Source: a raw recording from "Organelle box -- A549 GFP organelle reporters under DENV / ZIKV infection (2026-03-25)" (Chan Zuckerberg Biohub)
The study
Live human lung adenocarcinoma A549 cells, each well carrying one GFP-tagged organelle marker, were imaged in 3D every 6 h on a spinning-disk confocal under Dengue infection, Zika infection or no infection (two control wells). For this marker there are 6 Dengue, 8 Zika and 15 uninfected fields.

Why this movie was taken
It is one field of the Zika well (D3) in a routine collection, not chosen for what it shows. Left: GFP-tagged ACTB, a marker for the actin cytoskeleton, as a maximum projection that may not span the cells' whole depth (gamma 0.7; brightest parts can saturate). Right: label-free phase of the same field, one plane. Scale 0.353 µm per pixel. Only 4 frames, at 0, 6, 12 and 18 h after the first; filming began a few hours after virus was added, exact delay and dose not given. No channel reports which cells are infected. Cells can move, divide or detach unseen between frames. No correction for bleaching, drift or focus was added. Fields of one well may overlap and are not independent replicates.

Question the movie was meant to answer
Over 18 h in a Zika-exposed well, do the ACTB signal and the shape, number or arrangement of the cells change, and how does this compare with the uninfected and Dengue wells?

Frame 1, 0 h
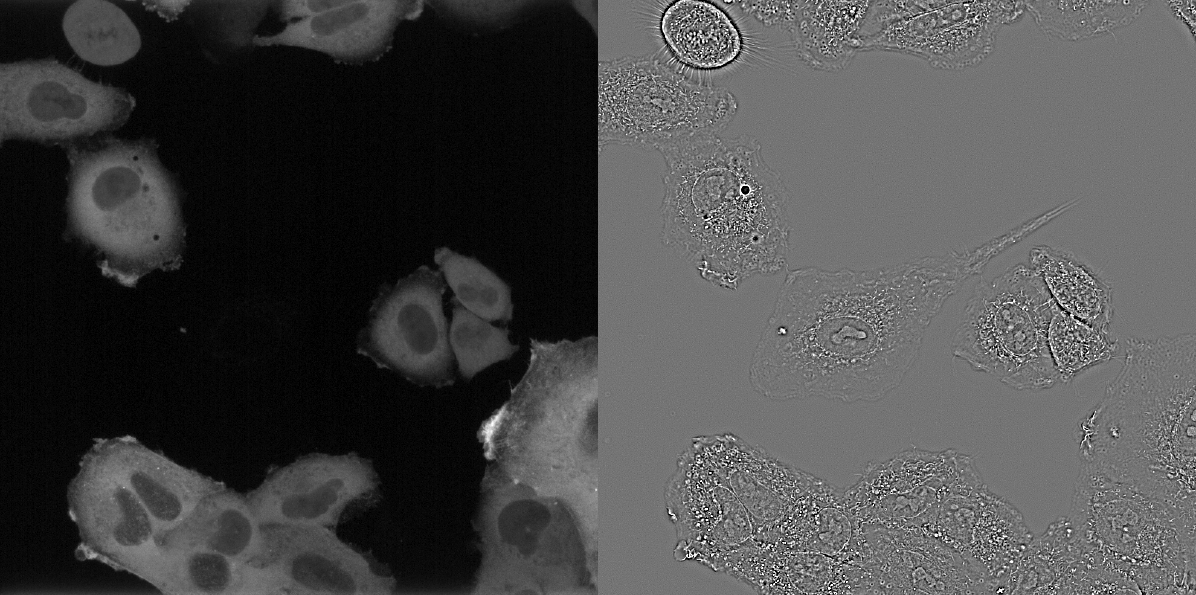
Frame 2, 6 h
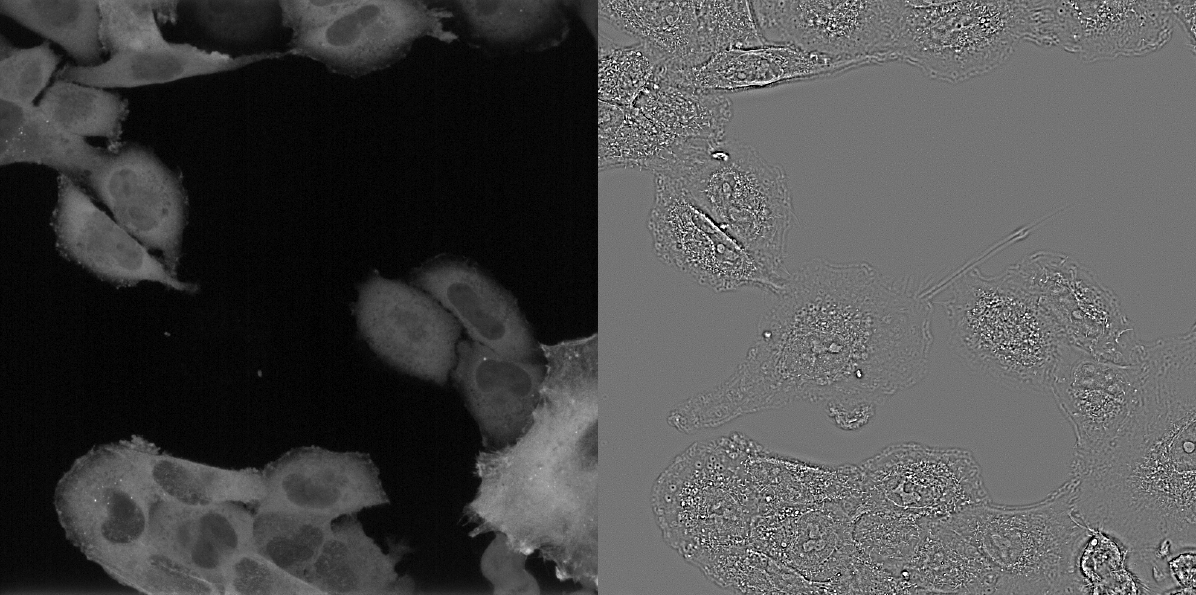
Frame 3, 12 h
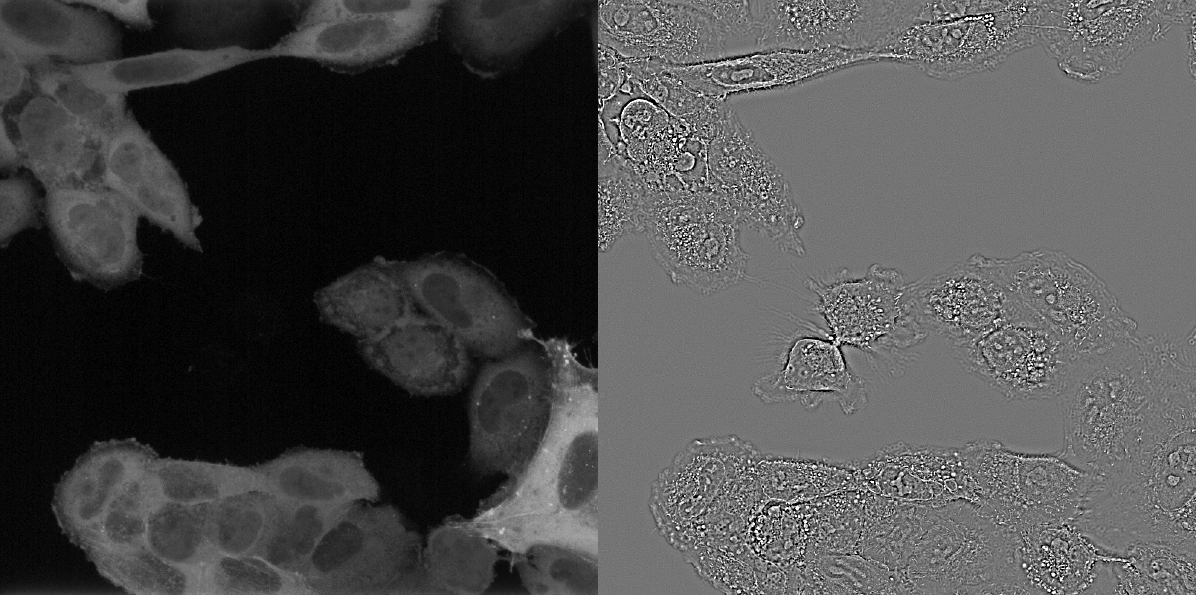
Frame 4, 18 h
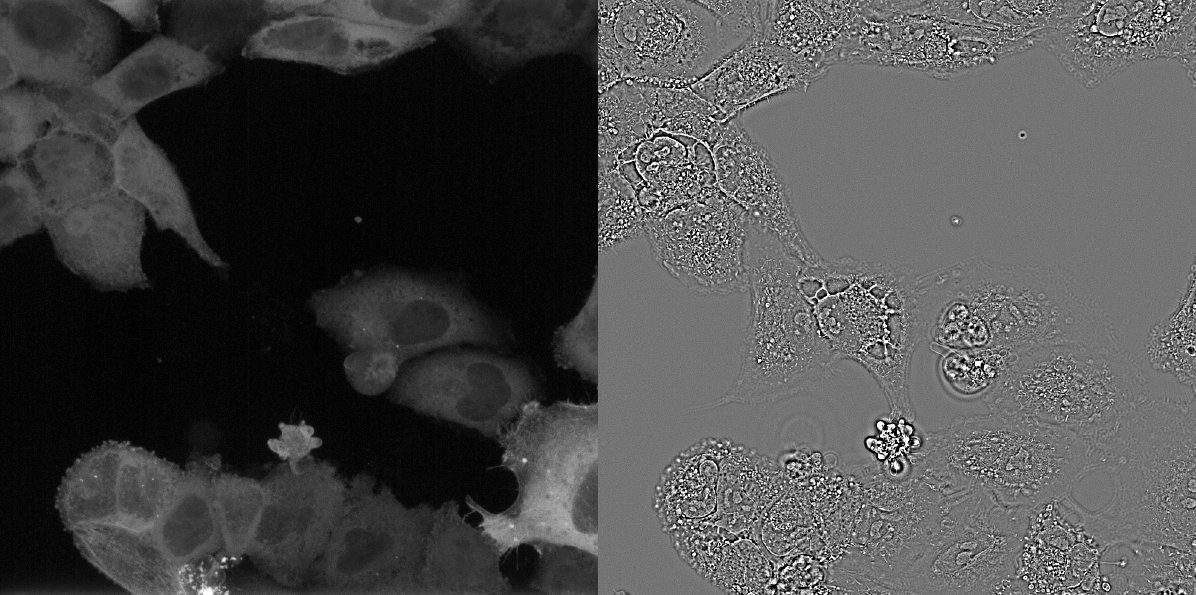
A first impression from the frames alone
Sister cells diverge: one fills with large clear compartments, the other does not. At 12 h two compact cells meet at a narrow point. At 18 h one has large clear compartments separated by thin septa around a compact centre, while its neighbour is flat and granular. If they are sisters, they share age, dish position and exposure history. The difference could then reflect unequal inheritance of virus, replication membranes or host state at division. Being nearly ACTB-invisible, this cell also argues that high GFP-actin expression is not needed for vacuolation.

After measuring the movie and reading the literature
One of two likely sister cells fills with vacuoles
In a Zika-exposed dish, an almost untagged cell probably divided, and six hours later one of the two likely daughters was ringed with large clear compartments while the other looked flat and granular in the plane shown; this is 1 pair, with no virus readout, and it cannot separate unequal inheritance from one cell simply going first.

Nothing in this movie reports infection, viral load or membrane identity, and it ends at 18 h. The tests that would show unequal inheritance, or a mere delay, cannot be run. What follows is 1 pair.

The observation holds. A single spread cell occupies the central gap at 0 and 6 h. At 12 h two compact cells sit there, joined at a narrow point with retraction fibres, like a pair that has just divided. At 18 h two touching cells remain: one ringed by about seven clear compartments with bright septa, the other flat and granular. Long bright ridges total 519 pixels in the first and 0 in the part of the second that was boxed. All stages are nearly free of GFP, which fits one lineage. But another very dim cell lies in the field, and at 18 h the two cells differ, 1.7 against 0.2% of a tagged neighbour, which does not help the case for sisters.

Both cells share a frame, so global focus or display is not the cause. The phase is a single plane, however, so lakes out of plane in the sister are not fully excluded. The GFP is a maximum projection and could hide lakes; it is not used to score them here.

The lakes are probably vacuoles linked to Zika. Comparable ones are clear in 1 of 2 other Zika fields, equivocal in the second, and absent in 2 of 2 uninfected fields, where one cell has small dark round bodies. One Dengue cell has small round vacuoles. With one well per virus this is an association, scored by eye. Zika-induced vacuolation is well documented.

The cause of the difference is untested. Another cell in the field already has lakes at 12 h, so onset is spread over time. If few cells are vacuolated and sisters are independent, most pairs containing a vacuolated cell will be discordant; both conditions are assumptions, and toxin-treated A549 sisters tend to die alike. Of 4 loosely readable pairs, 1 is discordant, 1 rounds up together, and 2 show no vacuoles.

The nearest paper opened saw vacuoles pass from mother to daughters, once to only one. Here no large lakes were visible before or just after division, by eye and with a softer 6 h frame, so they probably formed later. The remark about the tag is fair for this 1 cell: high GFP-actin is not required for vacuolation.

Best explanation: asynchronous onset in a probable sister pair (about 65%). Decisive test: many tracked divisions with a virus reporter, comparing sisters with unrelated neighbours and following the lagging sister longer.

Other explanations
(a) Unequal inheritance of virus, replication membranes or host state, about 10%. For: shared history until division; the upper 12 h cell looks richer in bright granules, but cell height differs. Against: no readout; 1 pair. 
(b) One infected and the other not, or infected after division, about 10%. Not separable from (a). 
(c) Not sisters, or the 18 h pair is not the 12 h pair, about 10%. For: 6 h gaps; another very dim cell in the lower group; GFP 1.7 versus 0.2% at 18 h. Against: one isolated cell, same place, contact, narrow bridge, retraction fibres. 
(d) The sister has lakes outside the single phase plane, about 5%. For: one plane only, and cells of different height. Against: that cell looks thin and spread. 
Separately, the lakes could be pockets under a lamella rather than vacuoles; untestable in this tag-poor cell. In tagged field 3 they look, by eye, GFP-dim but not black with a GFP rim, not measured; the GFP is a maximum projection, so cytoplasm above or below could fill them in. A global focus or display change cannot make the difference, since both cells are in one frame.

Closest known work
Nearest opened: PMC6039982 (passages read), A549 cells tracked under a marine toxin. Same: cell line, sisters, vacuoles; one example of a single vacuole going to one daughter, another of sisters sharing vacuoles; sisters tend to die by similar modes, which speaks mildly against sisters behaving independently. Differs: toxin; vacuoles already in the mother. Left as new: 1 probable pair in a Zika well with no large lakes seen before division. 
PMC9555206 (passages read): Zika-infected neural progenitors, 217 of 247 virion-positive cells (88%) vacuole-positive; cites Monel et al. 2017 for vacuolation and paraptosis-like death in HeLa, fibroblasts and astrocytes. Differs: no lineage. Monel not opened (the id I tried was unavailable). 
Abstracts only: PMC9431523 (Zika in A549 by impedance); PMC5671993 (HSV-1 gene expression onset varies by more than 3 h between cells); PMC4697819 (phage episome inherited by one bacterial daughter).

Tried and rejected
Two lake detectors missed the obvious lakes; the first found nothing anywhere, the second marked features mainly in uninfected fields. Discarded, their zeros carry no weight.
Long bright ridges, µm per 1000 µm2 of cell, at 0, 6, 12, 18 h: main 16.9, 12.3, 34.7, 65.7; Zika 1 11.2, 24.3, 10.2, 49.2; Zika 3 19.8, 12.1, 21.2, 76.7; uninfected 23.6, 6.3, 5.8, 7.4 and 16.6, 4.1, 13.1, 18.2; Dengue 10.8, 6.4, 20.6, 24.8. The groups overlap before 18 h, and Zika 1 at 12 h is below one uninfected field. The measure also marks dead, rounded and ordinary cell edges, and focus varies: a mixed cytopathic measure, not a vacuole count.
Sister pairs by eye, loosely tracked: 4 readable, of which 1 discordant (the gap pair), 1 apparently both rounded at 18 h, 2 with neither vacuolated (right-hand pair from 0 h; isolated pair in Zika 1). Too few for a statistic; the fraction of vacuolated cells was not counted.

